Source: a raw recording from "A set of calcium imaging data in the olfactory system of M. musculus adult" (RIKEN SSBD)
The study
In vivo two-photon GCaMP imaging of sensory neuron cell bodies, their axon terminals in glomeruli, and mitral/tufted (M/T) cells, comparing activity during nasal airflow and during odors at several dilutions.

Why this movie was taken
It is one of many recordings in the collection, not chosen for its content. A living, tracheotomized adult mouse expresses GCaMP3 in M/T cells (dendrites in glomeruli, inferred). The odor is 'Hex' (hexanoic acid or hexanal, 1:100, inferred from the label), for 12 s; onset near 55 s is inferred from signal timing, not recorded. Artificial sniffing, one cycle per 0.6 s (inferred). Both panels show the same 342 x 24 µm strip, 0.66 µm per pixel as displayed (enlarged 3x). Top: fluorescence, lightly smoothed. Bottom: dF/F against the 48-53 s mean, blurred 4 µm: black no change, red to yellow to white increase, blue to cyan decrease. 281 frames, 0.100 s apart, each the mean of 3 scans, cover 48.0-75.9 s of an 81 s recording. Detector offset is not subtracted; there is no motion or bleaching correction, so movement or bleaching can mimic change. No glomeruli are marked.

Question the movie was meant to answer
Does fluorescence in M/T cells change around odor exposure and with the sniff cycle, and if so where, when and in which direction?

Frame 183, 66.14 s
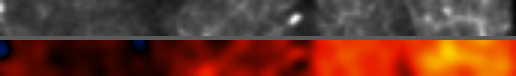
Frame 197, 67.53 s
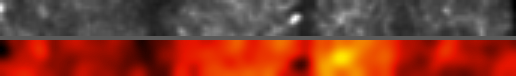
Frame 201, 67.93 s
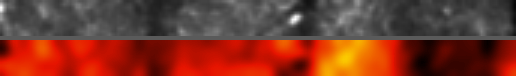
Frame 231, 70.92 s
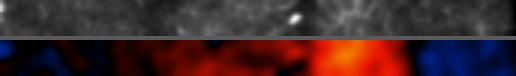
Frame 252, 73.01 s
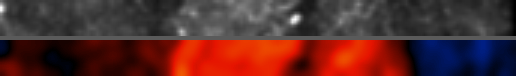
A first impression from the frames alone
Two weakly odor-driven territories reach their largest responses as the strong glomerulus shuts down. Seen: the opposite flank reaches about 36% near 67.8 s and the middle about 43% near 68.2 s, both above anything during odor. Meanwhile the first glomerulus falls to near reference. The notes report the same in three other recordings with this odor label, so chance variation is unlikely. Known: odor-offset responses occur in neurons around glomeruli [PMC3578271]. Inferred: release from lateral or feedback inhibition, an offset response in the sensory axons, or a mechanosensory response to an airflow change at valve closure. The last is attractive because both territories already followed airflow before odor.

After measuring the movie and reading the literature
Weakly driven olfactory territories peak after odor ends
When a 12-second odor ends and the strongest glomerulus in one imaged strip of a mouse's olfactory bulb goes quiet, two weakly responding territories rise for about two seconds above their highest level during the odor, in all four recordings by peak height but convincingly in both territories in only two.

What cannot be tested comes first. There is no clean-air valve switch, flow trace, second odor duration or axon imaging here, so the cause of the effect is open. All four recordings share one field and odor label.

A mouse olfactory bulb was imaged while odor was drawn through the nose by an artificial sniff every 0.6 s. One glomerulus responded very strongly and two territories weakly. The first reader reported that the weak ones reach their highest level as the strong one shuts down. In the main movie this is correct: the flank peaks at 34.9% (20.0% at most during odor), the middle at 44.1% (28.8%), while the strong glomerulus falls from a mean of 80% to 3.4%.

By peak height it holds in 4 of 4 recordings. By a stricter test, a step larger than any during odor, it holds in 3 of 4 for the flank, 2 of 4 for the middle and 2 of 4 for both together. Recording 18 fails, and a slow ramp explains it. The second, well-driven glomerulus has no consistent step. A small step in the dark gap shows that part of the signal is diffuse. Rigid motion correction changes nothing; focus change is untested. The displayed data are three-scan means, and dF/F is blurred 4 um; neither would make a step at odor offset with glomerular borders.

One further measurement concerns timing. In the middle territory odor delays the sniff rhythm by 56-68 ms. In 67.6-69.4 s it is back within -12 to +17 ms of its pre-odor phase in 4 of 4 recordings. Unblurred data, sub-regions, background subtraction and a simulated step do not remove or reproduce this. Against a simple account, two recordings return a sniff later than the others, all drift late again by 72 s, and the flank returns in only 1 of 4. The flank's rise is mainly tonic; in the middle, peaks rise more than troughs.

Release from inhibition is my preferred explanation (0.4), but neither territory was below baseline during odor. A flow change at valve closure (0.25), and residual odor or an axonal offset response (0.22), remain open.

The nearest paper opened is PMC4219419, which reports occasional mitral off-responses; PMC3578271 reports OFF responses in juxtaglomerular cells. Offset excitation is therefore known. What may remain new is the phase return in one territory of one field. The source paper could not be opened and may already show it.

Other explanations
1. Mechanosensory response to a flow change at valve closure, about 0.25. For: both territories follow airflow before odor; the flank also rises briefly after onset (4-trial peak 14, then 7-8); the middle returns to its airflow phase. Against: sniff period is unchanged and the flank lift is mainly tonic and lasts about 2 s. No flow trace, so a sustained small change is not excluded.
2. Residual odor passing a more effective lower concentration, or an offset response in sensory axons, about 0.22. For: the flank keeps an odor-like phase in 3 of 4; middle phase is again delayed by +28 to +67 ms at 72-73.8 s; non-monotonic M/T concentration responses exist (PMC11908152). Against: the middle's phase return just after offset; almost no sniff modulation left in the strong glomerulus, which may however be adapted.
3. Spontaneous state shifts or continued ramp, about 0.09. For: sudden lifts during odor (about 63.5 s in 18, 64.5 s in 16); the ramp suffices in 18 (residual -0.6 flank, -4.1 middle). Against: all four recordings change at the same time.
4. Motion, focus or haemodynamics, about 0.04. Against: rigid correction changes nothing, borders are glomerular, neighbouring territories move in opposite directions. z-motion and blood signal are not measured.

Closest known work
Nearest: PMC4219419 (opened): mitral cells occasionally show off-responses; none in almost 1000 external tufted cell-odor pairs. Same: mouse bulb output neurons, two-photon calcium. Differs: cells, not glomerular dendrites; no sniff-phase measure in the passages read.
PMC3578271 (opened): OFF calcium responses in juxtaglomerular neurons, latency following odor duration. Differs: other cells; duration was controlled there, not here.
PMC6397952 (opened): a subset of M/T cells prefers concentration decrements across sniffs. Differs: partial steps, read out as spike counts.
PMC3610170 (opened): apparent offset responses in awake mice from sniff bursts. Differs: sniff period is unchanged here.
PMC8127944 (opened): counts 1 s after the plume because inhibition can give excitatory rebound in tufted cells. Differs: offset not quantified in passages read.
PMC8059884 (opened): varied glutamate dynamics, including slow facilitating rises with hexanoic acid as an example. PMC11908152 (opened): non-monotonic M/T glomeruli. PMC3027679 (opened): airflow entrains rat M/T cells.
Left as possibly new: the territory-by-territory offset rise set against the strong glomerulus, and the phase return of the middle territory.

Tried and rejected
Extra tests, middle territory. Processing: the unblurred gray panel gives the same phases as the 4 um-blurred map. A late-odor rhythm with the measured step added and no phase change gives +57 to +79 ms (16, 17, 20) and +47 to +67 ms (18) after offset, so the step does not fake the return. Bleed-through: left, centre and right thirds and the gap-subtracted signal return, though one sub-region value is +31 (right third, 18). Stronger drive alone: level and phase within odor correlate +0.49, +0.35, +0.05, -0.24, giving no advance with level except weakly in 20; offset levels exceed the tested range.
Against my reading: return is complete at once in 16 and 17 but about one sniff later in 18 and 20 (+42, +32 ms at window start 67.4 s). From 72 s phases are +28 to +67 ms. The gap returns only partly (42, 25, 22, 56 ms). Flank returns only in 16. My earlier statement that the lift is mainly tonic in both territories is withdrawn for the middle.
Also rejected: rigid motion, repeated frames and saturation, change of sniff period. The ramp is rejected in 16, 17 and 20, not in 18.

